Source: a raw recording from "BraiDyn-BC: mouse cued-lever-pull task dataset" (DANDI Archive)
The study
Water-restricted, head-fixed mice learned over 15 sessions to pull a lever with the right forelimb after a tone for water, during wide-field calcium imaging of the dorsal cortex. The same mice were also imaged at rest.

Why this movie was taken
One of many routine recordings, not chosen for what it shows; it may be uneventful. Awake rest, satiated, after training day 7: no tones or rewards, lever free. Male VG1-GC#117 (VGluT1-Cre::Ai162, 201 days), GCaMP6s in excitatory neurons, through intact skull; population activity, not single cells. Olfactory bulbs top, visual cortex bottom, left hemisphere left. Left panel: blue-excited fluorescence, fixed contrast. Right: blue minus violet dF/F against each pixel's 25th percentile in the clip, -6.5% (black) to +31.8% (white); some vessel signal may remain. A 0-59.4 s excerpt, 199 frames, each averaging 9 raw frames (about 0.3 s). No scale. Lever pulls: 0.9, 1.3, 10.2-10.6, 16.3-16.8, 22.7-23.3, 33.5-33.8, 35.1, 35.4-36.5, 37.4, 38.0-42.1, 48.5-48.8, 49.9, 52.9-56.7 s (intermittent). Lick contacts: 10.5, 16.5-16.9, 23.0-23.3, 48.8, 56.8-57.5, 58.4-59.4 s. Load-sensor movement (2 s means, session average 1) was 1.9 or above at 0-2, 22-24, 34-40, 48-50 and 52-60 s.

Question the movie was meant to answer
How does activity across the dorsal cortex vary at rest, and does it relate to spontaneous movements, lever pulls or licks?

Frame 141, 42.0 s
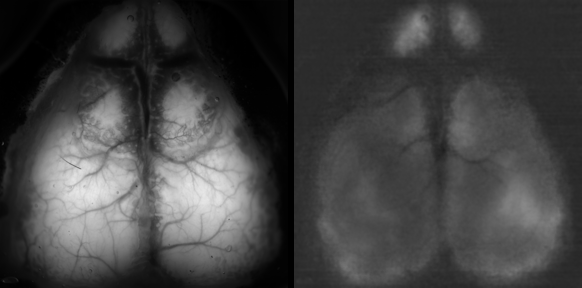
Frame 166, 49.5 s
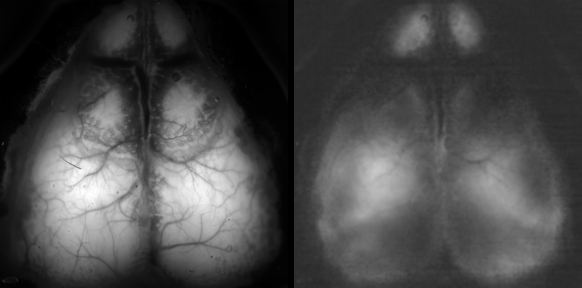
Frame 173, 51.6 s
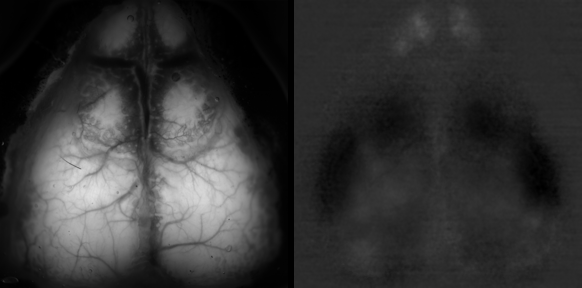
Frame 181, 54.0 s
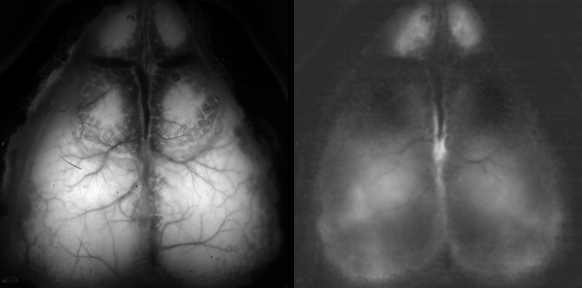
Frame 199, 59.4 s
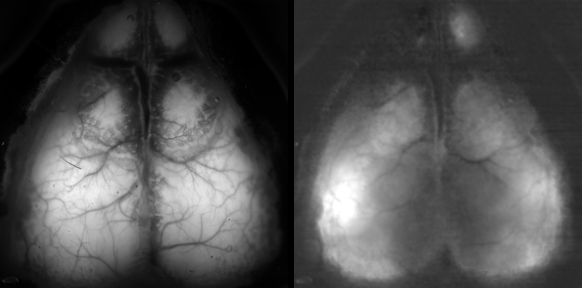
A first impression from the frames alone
Right bulb and left face cortex are high together, as one right-sided facial event would predict. Seen: from 57.6 s the left bulb weakens while the right stays bright; the left lateral cortical focus exceeds the display range from 58.2 s; at 59.4 s the left bulb is at baseline while the right bulb and left focus are both strong. Established: bulb input is mainly from the same-side nostril, whereas whisker and face input to cortex is crossed, so these two places both represent the right face. Inference: right-sided grooming, paw contact with the right snout, or a blocked left nostril could link two changes the notes treated separately. Against a simple link, the right bulb dims near 58.5 s while the cortical focus is largest.

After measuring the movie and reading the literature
Two smell centres briefly decouple near lick contacts
In one two-second episode in one resting mouse, the two olfactory bulbs, which normally rise and fall together, came apart (the left fell first, then the right) while face-related cortex was very active on both sides; the cause was not observed, and one right-sided face event is not shown.

The tests that would settle the cause, face video and airflow at each nostril, could not be run here. What is seen is one episode, in one mouse, at the end of the clip.

For 57 s the two olfactory bulbs rise and fall together (correlation 0.97). Then the left falls from 12% to under 2% by 57.9 s while the right stays near 9%. The left partly recovers as the right falls, and at 59.4 s the left is at baseline with the right rebounding. After gain matching, the right excess is 8.3 and 7.4 robust SDs, stable to moving the ROIs. Clear opposite steps occur twice here and in 0 of 5 other clips. The bulbs are not strictly antiphase: within the episode they still correlate at 0.63.

The raw blue image shows it, residual motion is below 0.1 pixel at the bulbs, and the spatial profile argues against a uniform shadow. A partial shadow cannot be excluded without the violet channel. Shared frame averaging should not split the two bulbs, but it could blur their timing.

Lateral cortex rises on both sides, to at least 29% on the left (clipped) and 22% on the right, after lever pulling ends and spout contacts begin.

A single right-face event is not supported, though not disproved. The episode begins with loss on the left, and bulb input is ipsilateral (PMC11540595). The bulb difference reverses at 58.8 s while the left cortical excess persists. Across clips the bulb exceeds 3 SDs at only 2 of 13 strong cortical asymmetries, both in this episode. Evidence the other way: signs agree at 10 of those 13 events and at 6 of 7 bulb events, and the gain-corrected correlation is positive in all six clips, though beyond circular shifts in only two. A weak crossed tendency remains open.

My best guess, untested, is that an orofacial or forepaw bout altered airflow at one nostril and then the other, while movement and touch drove face cortex in parallel (about 50%). Licking itself does not predict it: 26 of 29 lick bouts show no bulb asymmetry above 3 SDs, including 4 of 6 in this clip. Mouse 109 gave one slower strong asymmetry. Central modulation of one bulb is also possible.

The source-paper passages I read link bulb activity to pupil size in a task session and do not mention laterality. Ipsilateral bulb drive is known from imposed odours and nostril suture; only a spontaneous left-then-right fall is left as new. The authors' right-face video, with nostril, tongue and forepaw keypoints, could test it at 57.3-59.4 s.

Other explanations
1. One right-sided face event driving both (first reader): about 15%. For: sign agrees at both peaks; gain-corrected asymmetries correlate positively at zero lag in 6 of 6 clips (0.12-0.40); sign agrees at 6 of 7 bulb events above 3 SD (4 of 5 outside the episode) and 10 of 13 cortical events above 3 SD (8 of 11 outside it). A weak crossed tendency is therefore possible. Against: at only 2 of 13 cortical events does the bulb exceed 3 SD, and both are this episode; circular-shift p<0.05 in only 2 of 6 clips after gain correction; the bulb difference reverses at 58.8 s while cortical excess stays at 7-9 points; correlation in frames 194-199 is -0.14, and -0.52 in a nearly unsaturated lateral ROI (six frames, so weak); left loss, not right gain, starts it.
2. Central or state-related change in one bulb: about 15%, not excluded.
3. Optical artefact (soft shadow from a raised paw, blood-flow residue): about 8%. The lateral profile and violet subtraction argue against a uniform shadow; a partial one cannot be fully excluded without the violet channel.
4. Nasal cycle: under 5%, too slow for sub-second reversals (inference).
5. Two coincident independent changes in an active bout: about 10%.

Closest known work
Nearest: PMC11540595 (opened by passages): awake mice, bulb responses to odour are nearly all ipsilateral, 8-10 times stronger on that side; naris suture reduces them strongly. Same: one bulb can lose drive alone. Differs: imposed odour and surgery; no spontaneous sub-second change, no dorsal cortex. Left as new: one spontaneous left-then-right fall.
PMC3610170 (opened by passages): sniff-linked global bulb signal in awake mice; no left-right decoupling in the passages read.
PMC6510533 (opened by passages): cortical activity largely bilateral; bulbs absent from the passages read.
PMC12307678 (opened by passages): bulb follows pupil; no laterality in the passages read.
PMC3166066, PMC3027679, PMC8018761, PMC5053491: not opened, search abstracts only; spontaneous bulb drive, airflow effects, one-nostril block, human nasal cycle.

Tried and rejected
Bulb gain mismatch and ROI placement; motion, duplicates; uniform shadow; licking alone (26 of 29 bouts below 3 SD). Not rejected: a weak crossed bulb-cortex tendency (positive correlation in 6 of 6 clips), central modulation, partial shadow. Could averaging or excerpting produce it? Nine-frame averaging blurs or aliases sniffs, but both bulbs share the same frames, so averaging alone should not split them; it could distort the timing of the opposite steps. The fixed per-pixel baseline cannot create a time change. Bulb values are well below display clipping; the left cortical focus is clipped. The excerpt ends during the episode, so its end and any repeats are unseen. Pixels are population signal through skull. Raw-difference correlations without gain correction were 0.40, 0.17, 0.30, 0.30, 0.14, -0.08, with p<0.05 in three of six clips. Ten searches found no report; this does not prove absence.

